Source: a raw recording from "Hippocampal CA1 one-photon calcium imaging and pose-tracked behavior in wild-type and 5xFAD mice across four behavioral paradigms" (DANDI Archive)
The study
A collection of 201 miniscope sessions from 47 mice in three open-field paradigms and a contextual fear task, made for asking how CA1 cells represent place, movement, objects and context across days, genotypes and treatments.

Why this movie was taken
It is one routine recording, not chosen for its content. Wild-type female H07, 7 months old, moved freely in a 44 x 44 cm arena with four fixed objects, day 3 of 4; no drug is mentioned. Dorsal CA1 is viewed through a GRIN lens; GCaMP6s brightens as calcium rises in active neurons. Left: fluorescence. Right: local dF/F above each pixel's 30th percentile, diffuse background subtracted, black 0 to white +6.8%; field-wide changes show only on the left. Pixels 2.12 µm; 178 frames, about 0.33 s apart, 0-59.43 s, starting 108 s into the session. Each frame averages 10 motion-corrected frames, so fast events blur; compression leaves blocky texture. Scored behaviour: in a corner throughout, speed 0-1 cm/s; motionless 10.6-12.4, 42.2-43.4 s; auto-scored rearing 14.7-15.3, 22.3-23.2, 27.6-28.2, 31.7-33.7, 39.3-40.1, 40.5-41.2, 43.5-46.5, 59.0-59.4 s.

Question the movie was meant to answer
Where and when does local calcium fluorescence change in CA1, and does any change relate to the scored behaviour?

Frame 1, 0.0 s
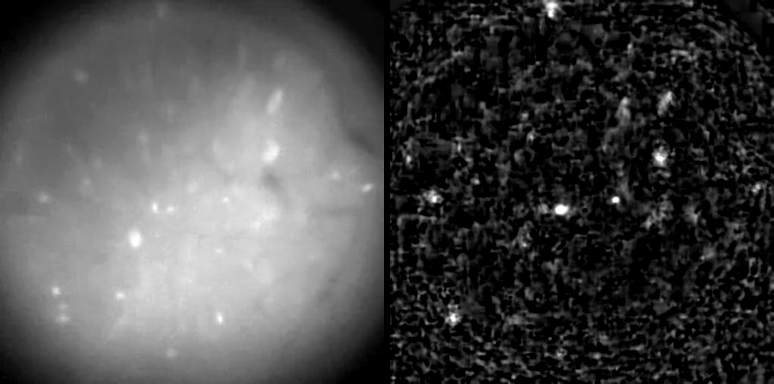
Dorsal CA1 is the hippocampal output field, where densely packed pyramidal neurons combine input from CA3 and entorhinal cortex under the control of local interneurons. Many pyramidal cells are known to fire mainly in particular places, and others respond to objects or movement; during immobility, brief population bursts can also occur. Spikes open calcium channels, and GCaMP6s reports the resulting rise, brightening within a few hundred milliseconds and fading over a second or more, so each signal outlasts its spikes. The CAG promoter used here is not neuron-specific; elsewhere in mouse brain it has labelled neurons and presumptive astrocytes (PMC8426581), so a source need not be a pyramidal cell. With this mouse staying in one corner, location hardly varies, and the minute mainly tests whether activity changes with pauses and rearing.

At the start, CA1 is sparsely active: a few compact, roughly soma-sized sources exceed their own baselines, most strongly two near the centre of the field and one toward the lower-left edge, with weaker ones scattered elsewhere. Broader, elongated patches are probably out-of-focus cells or processes. Resting brightness is a poor guide to activity: the brightest raw cell, left of centre, shows only weak dF/F, while the resting-bright immediate neighbour of the strongest source is moderately raised. The broad haze is mostly out-of-focus fluorescence. One frame cannot show whether the active cells are rising or decaying, and no rearing is scored now.

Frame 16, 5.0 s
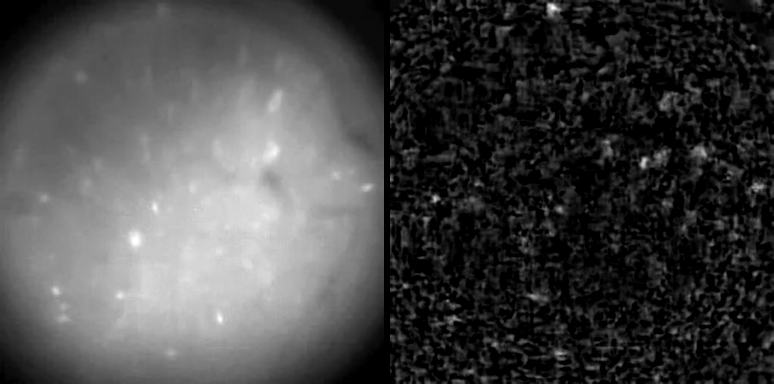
CA1 activity turns over from cell to cell during these five seconds. The strongest central source stays high until about 1.7 s, then decays to a faint trace by 5.0 s, with a small rebound near 4.4 s. Its close neighbour, some 30 µm away and already moderately raised, climbs to its own peak at 2.0-3.4 s before fading. They overlap, but their offset peaks suggest separately active cells. The small central source holds longer, then drops after about 3.7 s.

Other sources, above and to the right of this group, brighten by 2.7 s and are gone or faint by 5.0 s, when a weak new one appears beside the persistently raised upper-right cell. The quick rises and slower fades fit brief spike bursts followed by calcium clearance and indicator unbinding.

The diffuse raw glow also swells by about a tenth between 1.0 and 2.0 s and subsides by 3.0 s, across the whole field. It could be pooled out-of-focus calcium, but blood volume or optics could also change it. Neither rearing nor motionlessness is scored here, so none of this needs either; sub-threshold head or body movements, or internally generated firing, could contribute.

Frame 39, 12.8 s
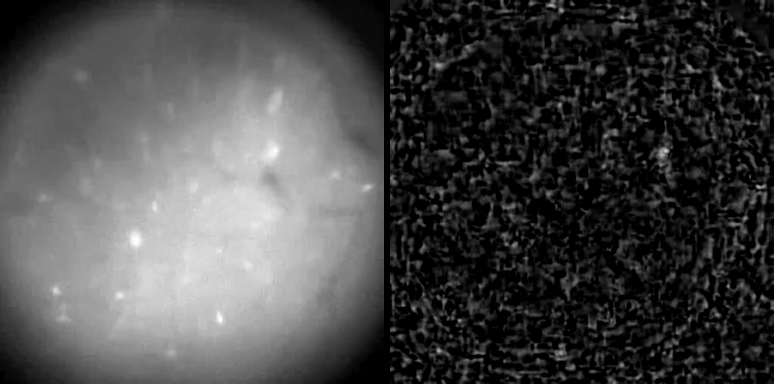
CA1 activity keeps passing between individual cells until about 10 s, then thins out, and by 12.8 s only a weak trace of one source remains. The central cell that was strongest at the start fires again: its signal recovers from its 5.0 s trough by 5.7 s, dips near 6.4 s, is high at 7.1-8.7 s and is fading by 10.1 s. A right-central cell is strong at 6.4 s and almost gone by 7.7 s. An elongated source is raised from 5.4 s, lost at 7.7 s and back at 8.7 s, so it too was probably active in separate bouts. By 10.1-10.4 s the resting-bright upper-right cell becomes the strongest, then decays slowly, much as expected for calcium clearance after spiking.

During the scored pause (10.6-12.4 s) almost no cell starts a new signal, and the diffuse raw glow sinks across the whole field to its lowest level so far at 12.1 s, then climbs back by about 9% by 12.8 s, as the pause ends. Both changes fit weaker movement- or arousal-related drive to CA1. However, cells and glow were already falling before the pause, and a diffuse glow cannot be assigned to calcium alone, so one pause cannot settle the cause.

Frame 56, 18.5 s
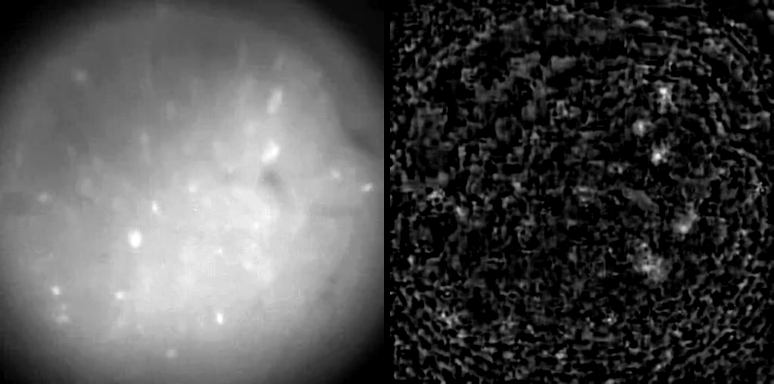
CA1 comes out of its quiet stretch soon after the pause ends. At 13.1-13.4 s, within about a second of movement resuming, a cell just above and left of the resting-bright upper-right cell lights up together with a close pair below it, while the diffuse glow is climbing by nearly 15% from its low. In head-fixed mice, place cells inside their fields fire more when quiet immobility turns active (PMC13400744); a similar lift in drive is plausible here, but one transition cannot show it.

This clutch precedes the scored rear (14.7-15.3 s). The upper cell dims through 15.4 s and is strong again at 16.1-17.5 s, so it probably fired in repeated bouts. The resting-bright cell is weak at 14.4-15.1 s and strongest at 16.5 s, a fresh calcium rise rather than the tail of its 10.1 s event. Broader sources emerge lower on the right by 17.5 s, and another, right of centre, strengthens by 18.5 s as the upper cells decay. Their diffuse outlines suggest out-of-focus or overlapping cells.

During the rear itself only a few modest sources are raised. The 16.5-18.5 s group follows it by a second or more, longer than the indicator's rise time, so a link to coming down is possible but unproven.

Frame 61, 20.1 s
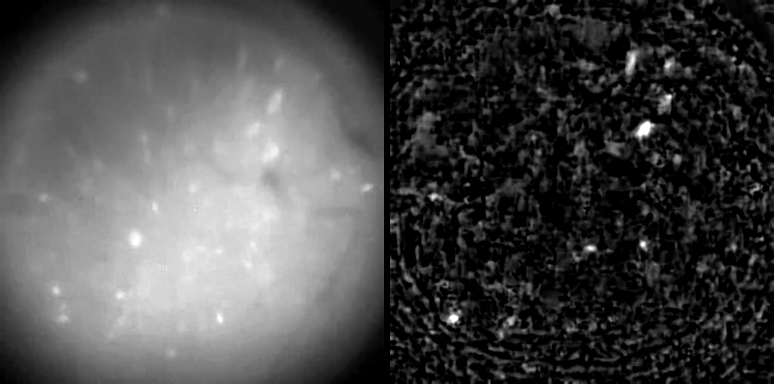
CA1 recruits a new set of cells as the post-rear group fades, with the densest clutch of onsets so far near 19-20 s. The cell just above and left of the resting-bright upper-right cell still glows at 18.5-19.1 s, brightens at 19.5 s, is intense by 19.8 s and stays so at 20.1 s. A jump this fast on a lingering signal fits a new spike burst, probably this cell's third bout since 13.1 s. Its resting-bright neighbour meanwhile decays to almost nothing, so the two are active separately.

A compact central cell has a shorter event, raised at 18.8-19.1 s, weaker at 19.5 s and lost by 20.1 s. Two elongated sources near the upper edge appear together at 19.5 s, and a lower-left cell strengthens from 18.8 s; the broad lower-right sources fade.

The diffuse raw glow rises with this clutch, by about 9% from 17.8 s to a peak at 19.1-19.5 s, over the whole field. The cells' staggered peaks argue against one synchronous volley, but a shared lift in excitability or input over a second or so is plausible; the glow alone cannot prove it. Neither rearing nor motionlessness is scored here, and the next rear is over two seconds away, so strong activity again needs neither.

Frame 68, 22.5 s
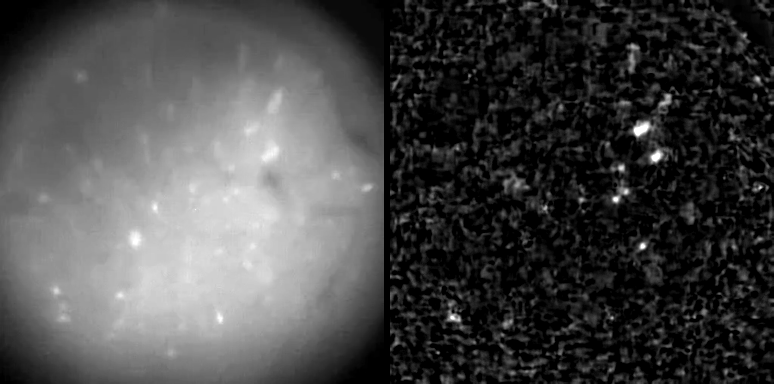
CA1 shifts its activity into a cluster of neighbouring cells on the right side, starting before the rear scored at 22.3 s. The strong cell above and left of the resting-bright one weakens through 20.8-21.5 s, then intensifies again by 21.8 s, probably a fourth spike bout. The resting-bright cell begins rising at 21.8 s and is strong by 22.2 s, so the pair can overlap; the earlier "active separately" holds only for that episode.

Below them, a small cell appears by 21.5 s and fades by 22.5 s, as its close neighbour brightens and another rises just above: staggered, not a synchronous burst. A right-central cell peaks around 20.8-21.5 s and declines, while the central and upper-edge sources fade.

Several onsets precede the rear, so rearing itself did not trigger them. Preparatory movement is possible, and this cell was also active before the first rear, but its bouts at 16.5 and 19.5 s had no rear so close behind.

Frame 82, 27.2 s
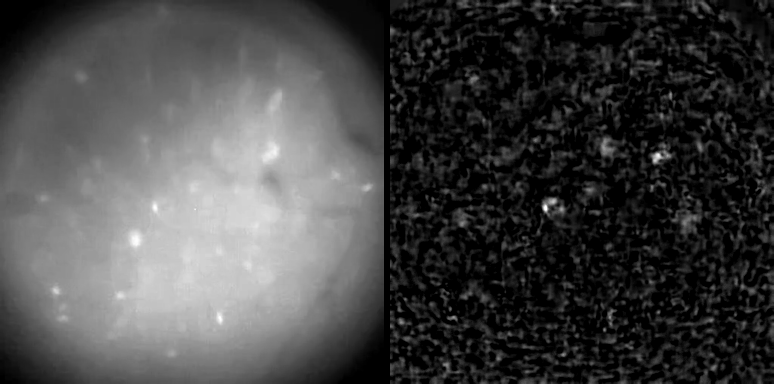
CA1 hands its activity from the right-side cluster to a pair of cells left of centre, then thins out. The upper-right pair stays raised through the rear (22.3-23.2 s). Of the small cells below it, two fade but the upper one strengthens again by 23.8 s and stays raised to about 25.5 s. The upper-left member of the pair is still strong at 24.2 s, probably sustained by further spiking, then much weaker by 24.8 s. Its resting-bright neighbour dims and recovers at 25.5-25.9 s, suggesting another bout.

The left-central cell, the neighbour of the cell that dominated the opening seconds, first rises at 22.5 s during the rear, sags by 23.5 s, then strengthens by 24.2 s and remains raised. At 26.2-26.5 s that former dominant cell, about 30 µm to its right, joins it; both are weaker by 27.2 s. A thin, faint extension from the left-central cell at 24.8 s could be a process or another, out-of-focus cell.

These onsets span the rear and the seconds after it, build one by one and do not recreate the large group seen after the first rear. With the next rear starting at 27.6 s, activity is declining beforehand, which weakens the idea of consistent preparatory recruitment.

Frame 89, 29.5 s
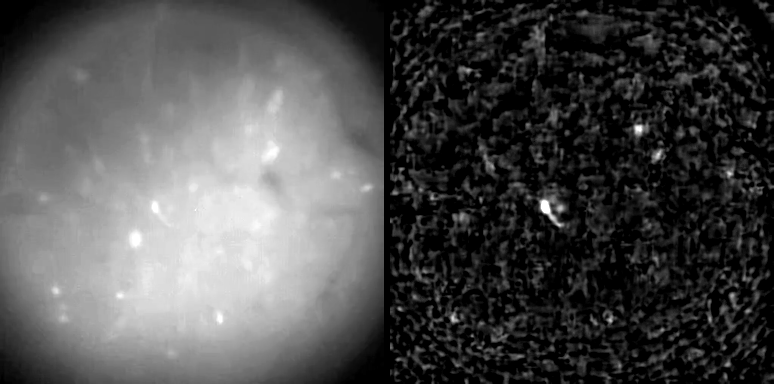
One CA1 neuron, the left-central cell, fills a process with calcium just after the rear (27.6-28.2 s). Its soma has been strongly raised since about 24.2 s, sags a little at 27.5-28.2 s and recovers by 28.9 s. At 28.9-29.5 s a thin curved extension, reaching roughly 50-60 µm from the soma, brightens continuously with it, also in raw fluorescence. This supports reading the faint extension at 24.8 s as a process. The process changes far more than the soma, which was already near the top of the display range, so the event is best read as renewed firing or extra dendritic calcium entry in an already active cell. Back-propagating spikes or local entry could both do this. Pyramidal dendrites mostly run across the cell layer, whereas some oriens/alveus interneurons have dendrites and soma in one focal plane (PMC6428725), so an interneuron is possible, but shape alone cannot identify it.

The upper-left member of the right-side pair reappears at 28.2 s, peaks near 28.9 s and weakens, while its resting-bright neighbour stays moderately raised. A diffuse source right of centre fades.

The left-central cell also strengthened after the previous rear, but it was active between rears as well, so a post-rear link remains tentative.

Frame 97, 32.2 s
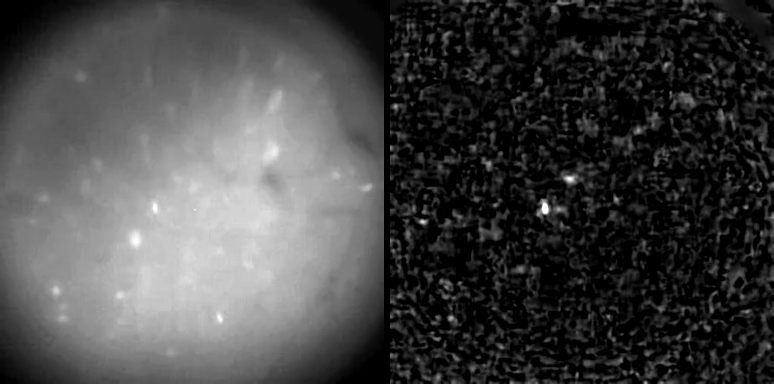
CA1 keeps a small set of cells active between rears, then most of them fall quiet around the onset of the rear scored at 31.7 s. The left-central soma stays bright throughout, so it probably keeps firing, while its process stays filled to 30.2 s, when its outer part is brightest, then dims and is lost by about 31.6 s. Thin processes are known to clear calcium faster than somata, and their weaker signal also sinks into the haze sooner. Three compact sources flank this soma from 29.9 to 31.2 s. The right-hand one lies exactly where the strongest cell of the opening seconds was, so it is a separate neuron; the lower-left and upper ones are probably further cells, though parts of the same neuron cannot be excluded.

The upper-left member of the right-side pair intensifies by 30.6 s and, with a patch beside it, falls sharply between 31.2 and 31.9 s. Two small right-central sources appear at 29.9 s and fade at different times.

The diffuse glow also falls by about a tenth between 29.5 and 32.2 s. Because several signals drop together near the rear, reduced drive or a slight focus shift is possible. Yet a new source up and to the right of the left-central cell strengthens by 32.2 s, so CA1 is not silenced.

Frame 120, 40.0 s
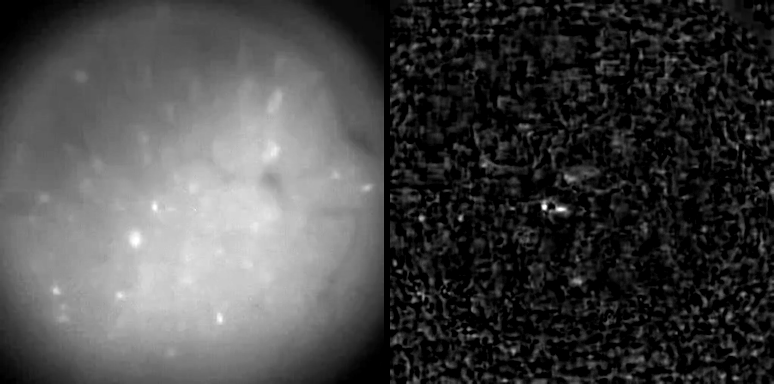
CA1 narrows to one persistently active neuron by the end of the rear (31.7-33.7 s), then recruits other cells in turn. The source up and to the right of the left-central cell is nearly lost by 33.6 s. The left-central soma stays raised at every sampled moment, though it looks smaller by 38.6 s. Calcium should clear within seconds, so this cell probably keeps firing.

Four small sources in the centre and right are raised together at 36.3 s, but they build one after another from 34.9 s: the far right one is already past its 35.3-35.6 s peak when others are at theirs. Most are weak by 37.3 s. The spread over more than a second fits separate firing better than one brief shared input, and it begins over a second after the rear.

The right neighbour of the left-central soma, the same cell that dominated the opening seconds, rises from 36.9 s, is the strongest source by 37.6 s and through 38.9 s, also in raw fluorescence, and weakens by 40.0 s. It climbs while the soma beside it holds steady, confirming separate cells, and it starts over two seconds before the rear at 39.3 s and declines during it, so rearing did not trigger it.

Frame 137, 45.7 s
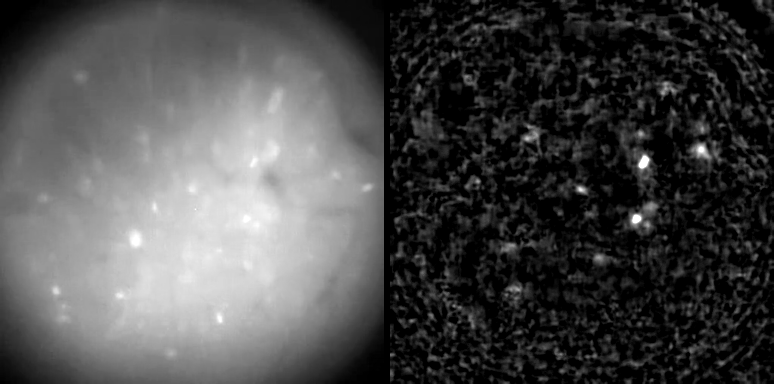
CA1 falls almost silent, then recruits new cells one after another during the longest rear so far (43.5-46.5 s). The left-central soma stays raised through the rear at 40.5-41.2 s, then fades from 41.6 s and is lost by about 44 s, so its long run of firing, about 17 s, has probably ended.

The quiet at 42.0 s comes just before the scored pause (42.2-43.4 s), and the diffuse raw glow sinks during the pause to its lowest since the first one, recovering once it ends. Two cells nevertheless fire inside the pause: the soma's right neighbour is strong again by 42.6 s, and a right-central cell rises with it. Stillness therefore goes with a quieter CA1 in both pauses, without silencing it.

During the rear, a central cell and two right-side cells are raised by 44.3-44.7 s. From 45.0 s a cell just below and left of the resting-bright one and another right-central cell rise together and become intense by 45.3 s, also in raw fluorescence; by 45.7 s the central cell and one of the right-side pair are fading. These last two begin over a second after rear onset, so posture, head movement or the return from stillness could drive them, but the previous long rear saw activity narrow instead.

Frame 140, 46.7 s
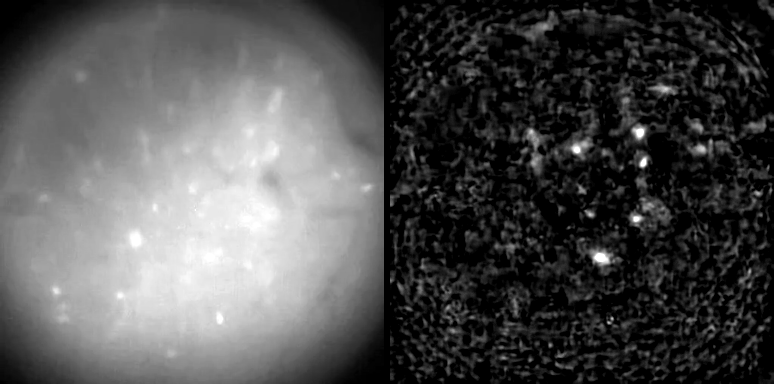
CA1 activity broadens late in the rear (43.5-46.5 s), as new cells join before the earlier ones have cleared, giving the widest recruitment so far. A cell below the right-central one jumps from faint at 45.7 s to intense by 46.0 s, while the familiar cell above and left of the resting-bright one climbs more gradually through 46.7 s. A third, farther left, emerges from 46.0 s and is strong by 46.3 s. The two cells that were intense at 45.7 s dim gradually, as expected for calcium clearance, and the small central source is lost.

The raw haze brightens with them, over the whole field and not just its centre, by about 6% from 45.7 s and 18% from the low at the end of the pause. Several resting-bright cells do not brighten in proportion, which argues against a simple change in illumination, so pooled out-of-focus neuronal or neuropil calcium is plausible. Blood volume or focus could still contribute. A broader population rise is therefore likely enough to take seriously, though the local onsets remain staggered.

These onsets begin over two seconds into the rear and before its scored end, so neither rising nor coming down explains them simply. They are also the end of a climb that began as the pause ended.

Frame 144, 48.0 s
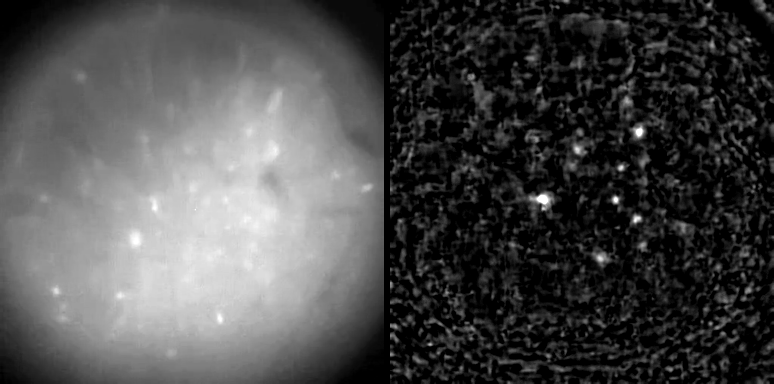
After the rear ends (46.5 s), CA1 lets most of its late-rear activity decay while a few new cells fire in turn. The strong cell below the right-central one fades steadily to a modest signal by 48.0 s, and the cell just below and left of the resting-bright one is much weaker by 47.7 s, as expected once spiking stops. The cell above them stays raised, so it probably keeps firing.

Two small right-central cells, both seen in earlier bouts, join separately: one appears by 47.0 s, peaks near 47.3 s and weakens, while the other appears at 47.3 s and persists. A left-central source then jumps from weak at 47.7 s to intense at 48.0 s, also in raw fluorescence. Its centre lies about 15 µm above the soma that bore the process, which is itself only modestly raised, so it is probably a different cell in that crowded group. Left-central activity also strengthened after two earlier rears, but not consistently.

The raw haze falls back by about 7% from its 46.7 s peak, so its rise was transient, lasting a few seconds like a calcium signal in the cells themselves; population calcium, blood volume or a brief focus shift all remain possible.

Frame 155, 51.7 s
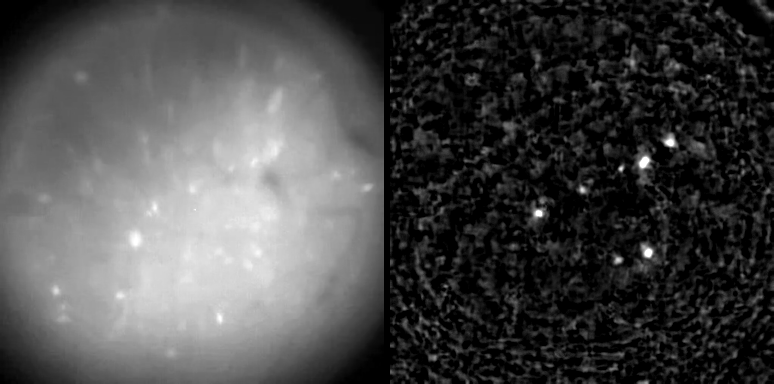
CA1 narrows to one strong left-central site, then several separated cells become active within about a second, with neither rearing nor a pause scored. The left-central site stays intense through 48.3-49.4 s and is really two sources: the cell that fired at 48.0 s and, just below it, the soma that bore the process earlier, which has become active again. What looks like a short downward extension is therefore probably that second cell. Both fade to weak signals by 51.0 s as calcium clears. Most post-rear sources are lost by 48.7 s. A small right-central cell builds from 49.7 s and a lower one is clear by 50.4 s; the first is faint by 51.7 s and the second is fading.

By 51.7 s the cell below and left of the resting-bright one has gone from modest to intense, joined by a source at the resting-bright cell's upper right, a lower-right cell and a small central one. A left-central source also brightens, offset below and left of the earlier two and matching a flank source seen near 30 s, so probably a third cell. A shared input or brief population event is plausible, but it involves few cells, fewer than late in the last rear, and chance overlap remains possible.

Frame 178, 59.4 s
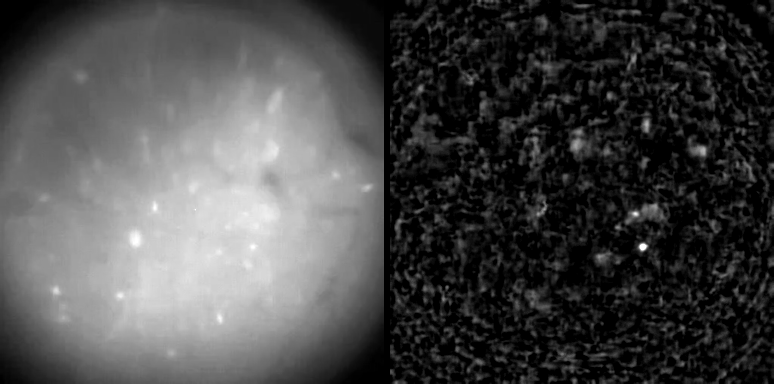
CA1 lets its brief cluster of activity collapse, then returns to handing activity between a few cells up to the final rear (59.0-59.4 s). Most sources raised at 51.7 s are gone or much weaker by 53.1-54.4 s, so the near-coincident firing was short-lived. Two adjoining left-central sources take turns: the lower-left dominates at 51.7 s, the upper-right at 55.1-55.7 s, also in raw fluorescence, and both are raised at 56.4-56.7 s. The upper-right one is the soma that bore the process earlier, and at 55.1-55.7 s part of the same process lights up again, more faintly. So this neuron has recurrent dendritic or neurite calcium events, this time with no rear or pause nearby.

The cell below and left of the resting-bright one fades by 54.4 s and is strong again at 57.4-58.1 s, a fresh bout before the rear. A compact lower-right cell also precedes it and persists at 59.4 s; it sits where a cell fired at 20-23 s, beside the one active at 51.7 s. During the rear only weak, diffuse patches join, possibly out-of-focus cells or a small focus shift.

Across this minute, activity follows rearing inconsistently. Both pauses, however, had few active cells and the two lowest levels of diffuse glow. With only two pauses and one corner sampled, that link is suggestive, and cell-specific links remain possible.

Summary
Dorsal CA1 combines CA3 and entorhinal input under local inhibition, and its pyramidal cells are known to fire sparsely. GCaMP6s turns their spike bursts into calcium signals lasting a second or more. Here a few scattered cells were raised at most moments, and the active set changed every few seconds. Two left-central cells about 30 µm apart peaked in turn at 0-3.4 s, and one fired again until 10 s. Cells and diffuse glow then fell to a low in the first pause (10.6-12.4 s). Cells on the right reappeared within a second of its end, a larger group followed at 16.5-18.5 s, and a further clutch of onsets came at 19-20 s. The other left-central neuron stayed raised from about 24 to 41 s and filled a process with calcium at 28.9-30.2 s. After a second low around the pause at 42.2-43.4 s, the broadest recruitment came at 46.0-47.0 s and decayed by 48.7 s. A brief cluster formed at 51.4-51.7 s and collapsed, and the process lit up again, faintly, at 55.1-55.7 s. Quick rises and slower fades fit spiking followed by calcium clearance.

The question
The movie answers this partly. Where and when is fairly clear: local calcium rises in compact, mostly soma-sized sources, centrally and on the right most often, as at 0.0, 20.1, 29.5, 46.7 and 59.4 s. Faint or out-of-focus sources remain uncertain.

Rearing shows no consistent relation. Several cells were active late in the 43.5-46.5 s rear, but activity narrowed during the 31.7-33.7 s rear, and strong events at 20.1 and 51.7 s had neither rearing nor a pause. Stillness shows a tentative one: both pauses had few active sources (about 2 on average, against 6 or 7 otherwise) and the two lowest levels of field-wide raw fluorescence, about 7% below the rest, which recovered as each pause ended. Two cells still fired at 42.6 s within the second pause, so stillness did not silence CA1. In this animal's clips from the two previous days, field-wide fluorescence also rose and fell with running speed. Two pauses in one corner cannot establish the link or show cause, and weak or cell-specific links to rearing remain possible.

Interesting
1. The left-central neuron filled the same thin process, reaching 50-60 µm from its soma, strongly at 28.9-30.2 s and faintly at 55.1-55.7 s. The soma was already active before the first event and outlasted the process. I am confident that it is a process, but not of its type. Back-propagating spikes in a dendrite are likely; the 17 s of sustained activity and a neurite lying in the focal plane would also suit an interneuron, which the CAG promoter does not exclude. Two-photon imaging with interneuron labelling could test this.

2. Field-wide glow fell in both pauses and rose by about 15-18% after them. Pooled neuropil and out-of-focus calcium, lifted by movement or arousal, is my preferred reading, because some resting-bright cells did not brighten in proportion, as they would with stronger illumination. Blood volume also changes fluorescence with movement: in cortex, calcium-blind GFP rose by about 1% at running onset (PMC12119086). My confidence in the calcium reading is moderate to low. A calcium-independent reference fluorophore and more pauses would test it.

3. Clutches of cells started together or nearly so at 13.1-13.4, 19-20, 45-46 and 51.4-51.7 s, the first three while the glow was rising. These might reflect shared input or population events, though frame averaging blurs synchrony and chance overlap is possible. Adjacent left-central cells had offset peaks but overlapped about as often as chance predicts, so they give no evidence of mutual inhibition. Unaveraged frames, simultaneous field recordings for sharp-wave ripples and time-shuffled controls across sessions would test it.

